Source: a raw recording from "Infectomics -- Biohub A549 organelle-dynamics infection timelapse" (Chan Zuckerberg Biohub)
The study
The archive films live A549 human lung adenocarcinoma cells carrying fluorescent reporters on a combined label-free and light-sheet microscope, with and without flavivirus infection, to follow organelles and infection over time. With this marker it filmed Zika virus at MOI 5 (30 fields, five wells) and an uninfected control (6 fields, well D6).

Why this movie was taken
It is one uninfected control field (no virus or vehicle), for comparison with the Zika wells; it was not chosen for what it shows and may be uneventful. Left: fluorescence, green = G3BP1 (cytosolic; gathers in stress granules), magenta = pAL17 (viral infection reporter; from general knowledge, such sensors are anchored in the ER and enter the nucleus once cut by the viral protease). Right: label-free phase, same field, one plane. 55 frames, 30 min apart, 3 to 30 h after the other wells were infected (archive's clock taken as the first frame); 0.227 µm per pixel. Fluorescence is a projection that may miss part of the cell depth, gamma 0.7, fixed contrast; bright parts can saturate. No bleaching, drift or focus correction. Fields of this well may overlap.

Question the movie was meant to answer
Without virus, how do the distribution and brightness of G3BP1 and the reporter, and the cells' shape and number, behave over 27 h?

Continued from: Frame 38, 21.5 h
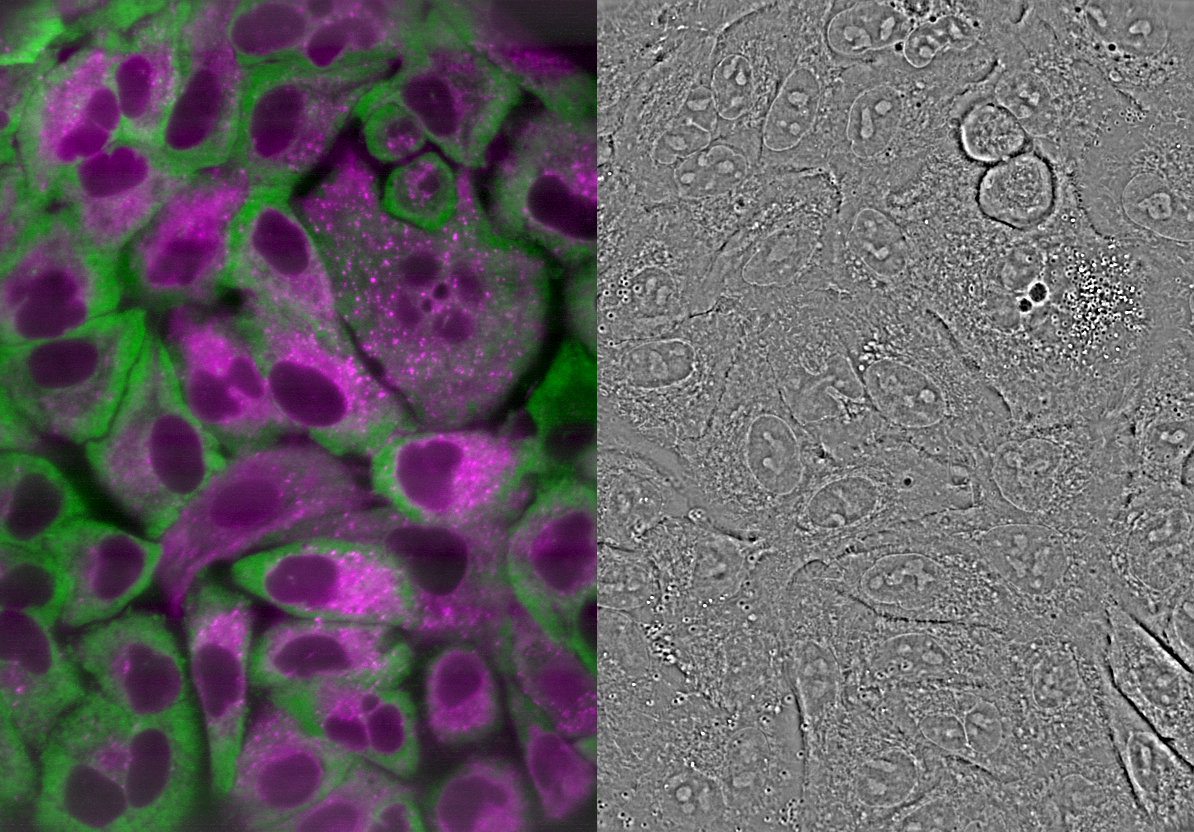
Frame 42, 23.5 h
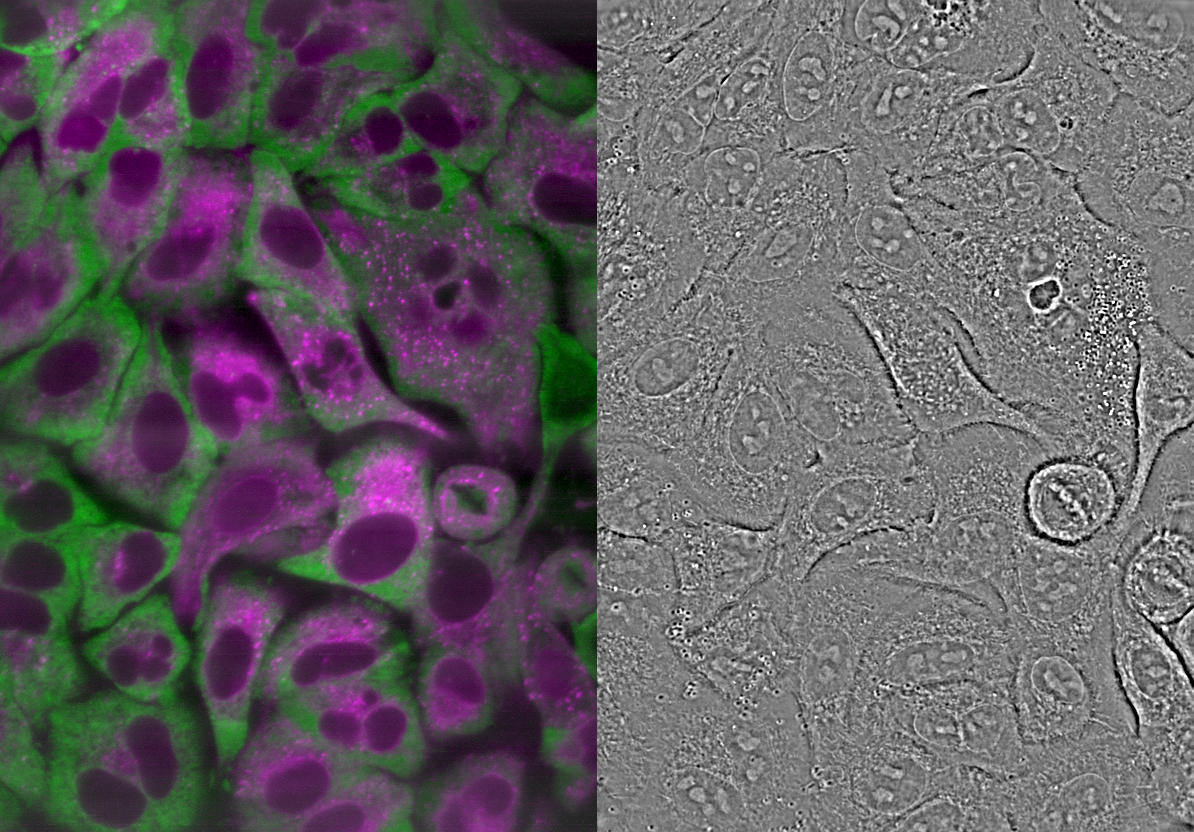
Three more mononucleate cells enter mitosis almost together, each keeping a nucleus until 23.0 h and losing it by 23.5 h. Right of centre, a cell whose nucleus had been indented by clustered reporter becomes compact with a smoother nucleus at 23.0 h, then a metaphase ball: phase shows a plate, inside a slot that excludes the reporter but admits G3BP1. The right-edge cell rounds up too. The central cell retracts only to a tailed shape, and reporter-bearing membranes surround irregular dark zones, presumably condensed chromosomes, so its stage is uncertain. It and the cell right of centre are the sisters born at 3.5 h, so they stayed nearly synchronous through a cycle of about 20 h.

The upper-right daughters had already flattened at 22.0 h and keep small, lobed nuclei.

In the giant cell, the round bodies apparently merge into one larger body of about 4 µm by 23.5 h, strengthening the vacuole reading. Left of centre, nuclear zones that looked separate now join in a curve around clustered reporter, favouring one indented nucleus over fragmentation. Below centre, a cell turns its reporter cluster and spreads upward, starting before its neighbour rounded. No clear G3BP1 granules form.

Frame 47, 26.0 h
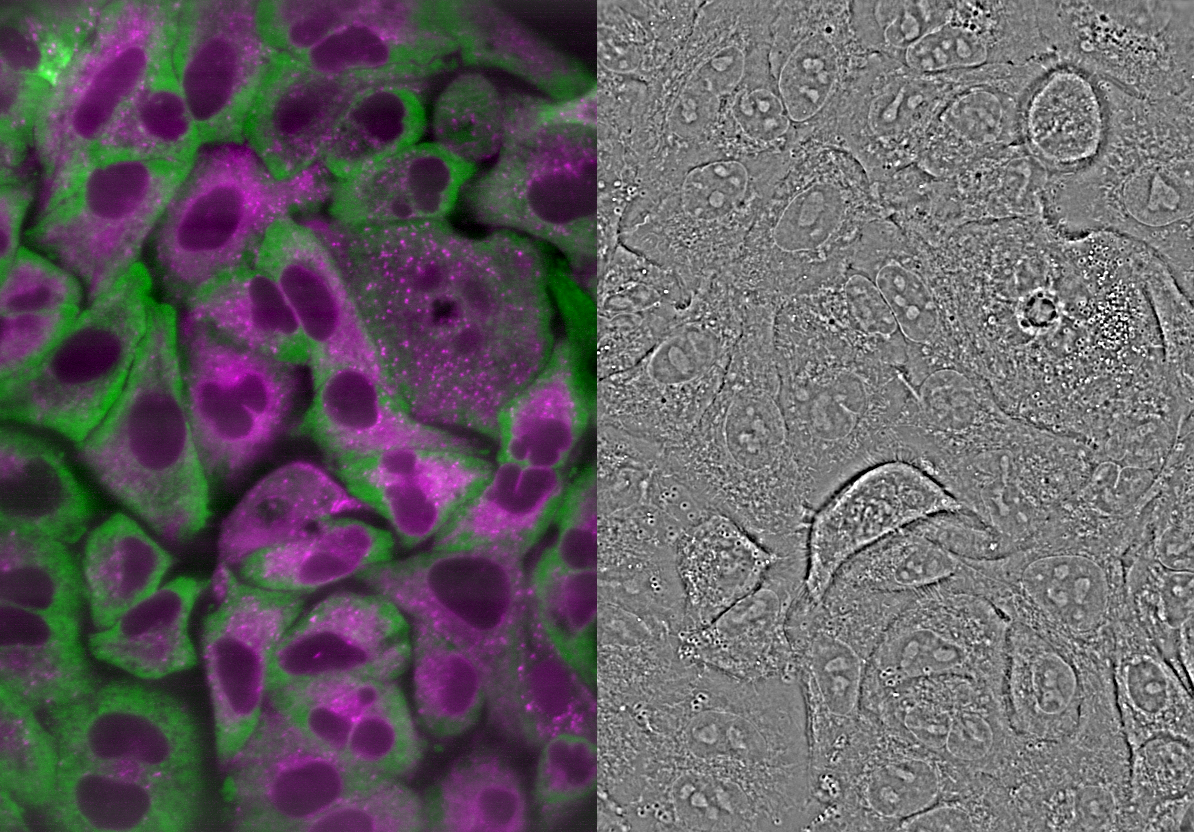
The wave of division continues: all three mitotic cells finish, and two more mononucleate cells go through mitosis. The central cell, which barely rounded, is two blebbing daughters by 24.0 h and has flattened by 24.5 h, so it was perhaps already near anaphase at 23.5 h. The cell below it keeps a nucleus until 24.0 h, shows a metaphase plate at 24.5 h and is two cells by 25.0 h, about 18.5 h after its own birth. A left-edge cell follows in step, and by 26.0 h its daughters have spread.

Several new nuclei are lobed or notched beside bright reporter, as after earlier divisions. The upper central daughter's nucleus now abuts its elongated neighbour's, mimicking a binucleate cell, although these nuclei are not sisters.

At 26.0 h the upper-right cell has rounded up, and the teardrop-shaped cell has retracted around a small irregular dark zone; both are probably entering mitosis. G3BP1 turns bright and patchy at the upper-left corner from 25.5 h. Crowding or debris could explain this, but local granules are not excluded; elsewhere it stays diffuse.

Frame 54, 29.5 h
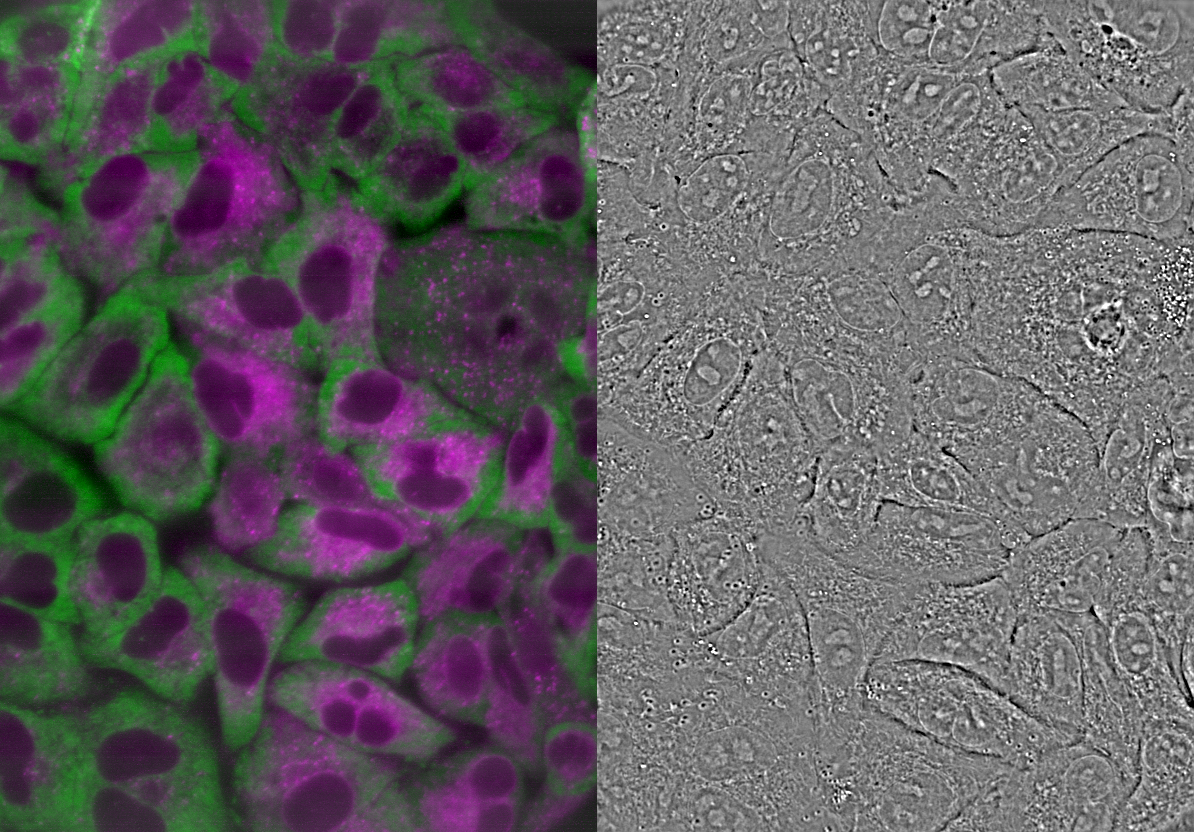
The uninfected sheet keeps dividing to the end. Both cells poised at 26.0 h cleave by 26.5 h, confirming mitosis. At the right edge beside the giant cell, a neighbour is a mitotic ball at 27.0 h, blebs at 27.5 h and leaves a smaller nucleated daughter in view by 28.0 h, its sister probably outside the field. A large lower-right mononucleate cell is two blebbing daughters by 28.0 h that flatten by 28.5 h, and an upper-left cell holds a metaphase plate at 28.5 h and has divided by 29.0 h.

The teardrop cell's daughters spread, but reporter stays hazy over their nuclei, even though phase shows nuclear rims and nucleoli. A cell to their left blurs similarly. Overlying membrane probably explains both, although some nuclear reporter is not excluded, so infection scoring needs a threshold above this.

Left of centre, the curved nucleus closes its bay to a thin reporter-lined cleft within a broad oval, so the indentation narrows without disappearing. The abutting central nuclei move apart, supporting two cells. The giant cell still does not divide; its puncta dim about as much as reporter puncta across the field, so bleaching, dilution or focus is likelier than a change peculiar to it, while its vacuole-like body persists. The upper-left G3BP1 patch becomes streaks along cell borders, favouring crowded edges over granules. Elsewhere G3BP1 remains diffuse, so 27 h of culture, division and failed cytokinesis produced no clear stress granules here.

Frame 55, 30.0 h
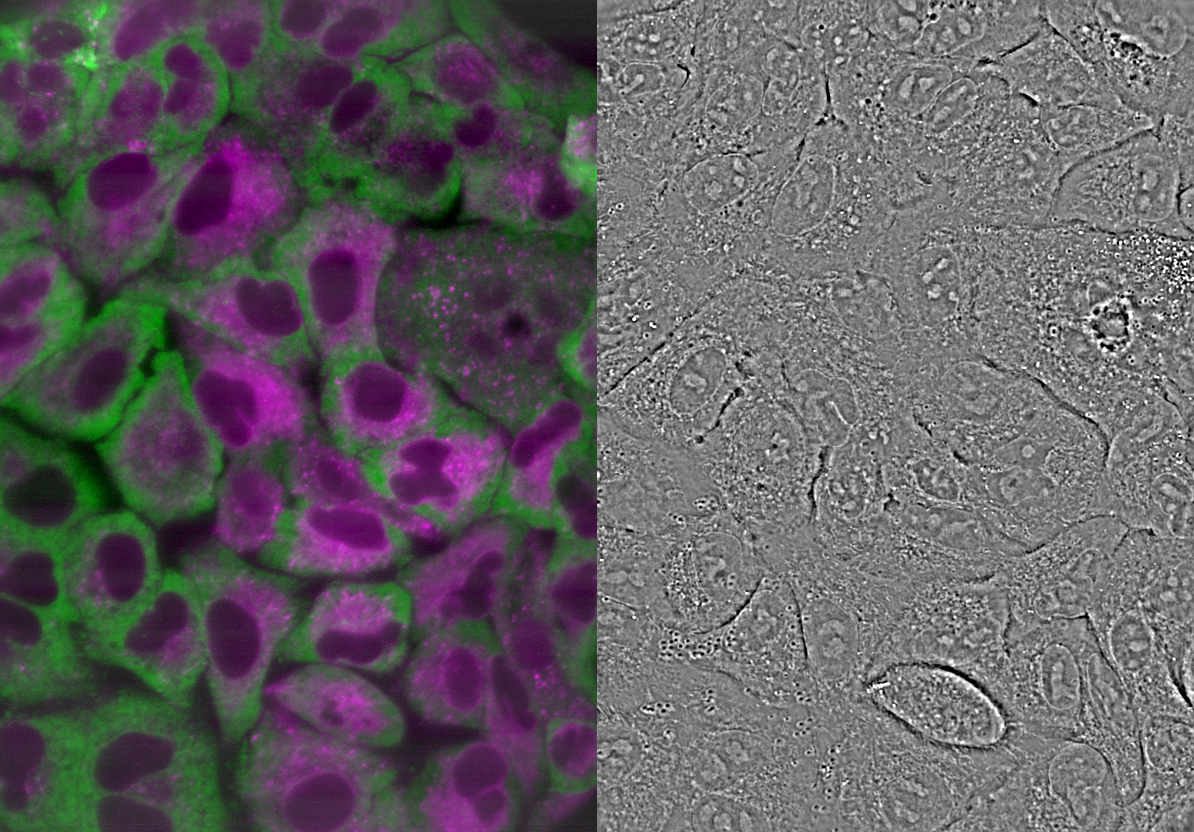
Another cell is apparently entering mitosis as the record ends. Near the bottom, the spindle-shaped cell with two round nuclear zones and a smaller one pulls in its tapered end within half an hour and becomes a smooth ovoid with a strong phase edge. All its zones give way to a small, irregular area surrounded by reporter-bearing membranes, probably condensing chromosomes after envelope breakdown, as in prometaphase. This cell is a bottom daughter born at about 9.5 h, and it has carried several rounded zones almost ever since. The two large ones have their own rims in phase, so they are probably separate nuclei. That did not stop it reaching mitosis after about 20.5 h, and the zones lost their envelopes together, as nuclei in one cytoplasm usually do. Early death is less likely but not excluded.

Right of centre, a nucleus half hidden by reporter now shows two broad lobes joined by a narrow bridge, favouring one indented nucleus over two. Reporter haze persists left of centre without clear nuclear accumulation.

The giant cell's puncta brighten more than the rest of the field, so bleaching alone cannot explain their dimming. The upper-left G3BP1 patch becomes compact and mottled again, which weakens my edge-only reading. It is continuous rather than made of round granules, and reporter puncta crowd there too, so overlap or debris remains likelier than stress granules. Elsewhere G3BP1 stays diffuse.

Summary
These uninfected A549 cells form a loose, migrating sheet that renews itself by division. A dividing cell retracts and rounds, its nuclear envelope breaks down so that G3BP1 enters the former nuclear area, and cleavage usually follows within about half an hour. The daughters bleb, flatten and rebuild nuclei that exclude G3BP1 within about an hour. At least 28 cells began cleavage in view, with bursts around 13–17 h and 23–29 h, and no death was clearly seen. Four cells followed from birth re-entered mitosis after 18.5–20.5 h, two of them nearly synchronous sisters.

Two cytokineses failed. A giant binucleate cell furrowed into three at 6.0 h, had two lobes by 7.5 h and was one cell again by 9.5 h. It showed four nucleus-like zones from 10.0 h and did not divide again. A bottom-left pair became one binucleate cell by 17.5 h. In contrast, an upper-right binucleate cell divided in two by 10.0 h. The pAL17 reporter, probably on ER and related membranes, regathered around new nuclei and thinned as cells spread.

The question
The movie answers this largely for distribution. G3BP1 stays diffuse and cytosolic from 3.0 to 30.0 h, entering the nuclear area only in mitosis. It forms no clear granules, although an upper-left patch from 25.5 h is unresolved; round G3BP1 puncta are plain in two Zika fields of the same plate from about 10.5–12 h. The reporter stays perinuclear or punctate and varies widely between cells. In well-outlined nuclei sampled at four times it averages about 0.7–0.9 of the surrounding cytoplasm and stays below 1.3, against a median near 1.8 in the Zika fields at 15 h. Protease-released, ER-anchored reporters are known to move into nuclei in this way (PMC9640912). Haze over nuclei (12.0, 29.5 h) probably reflects overlying membrane; it cleared in the cells where this could be followed, but the latest cases had not cleared by the end.

Cells increase from roughly 34 to 54 in view, grow more crowded and become generally smaller, although migration across the borders also changes the count. Mean field brightness falls by about a fifth for both markers and bright reporter puncta fade by about half. Steps at 8.5 and 17.5 h recur in other fields, including Zika wells, so they are instrumental; thickness, focus and bleaching confound the slow decline. One field cannot show variation between wells.

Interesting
1. The giant cell's three-way cleavage collapsed, and it then went 24 h from furrowing without dividing, only about 4 h beyond the cycles measured here. The regression is clear; extra centrosomes and a cell-cycle arrest are guesses. Extra centrosomes after failed cytokinesis can activate p53 and p21 through the PIDDosome (PMC5287111), and A549 cells have wild-type p53 (PMC6835885). Centrosome and DNA labels, a FUCCI cell-cycle reporter, p21 staining, p53 knockdown and longer filming would test this.

2. Many newborn nuclei are lobed or curve around clustered reporter, with different fates. One smoothed just before mitosis (23.0 h), one narrowed its bay to a lasting cleft (27.5–30.0 h), and a bottom daughter kept several rounded zones from about 10 h until mitosis at 30.0 h. Reversible indentation by Golgi-like membranes is likely in the first, persistent separate nuclei in the last. Lamin, chromatin and Golgi markers imaged in 3D, with and without microtubule or Golgi disruption, would separate these.

3. Round bodies between the giant cell's nuclei appeared at 15.5–16.0 h at about 2 µm, swelled and shrank, and apparently merged into one of about 4–5 µm by 25 h. I am moderately confident that they are vacuoles, and unsure whether they are endolysosomal or linked to the failed division; the fading of reporter puncta is shared by the whole field and does not support a link. LAMP1, dextran uptake and a lipid dye would identify them; comparing more multinucleate cells would test the link.

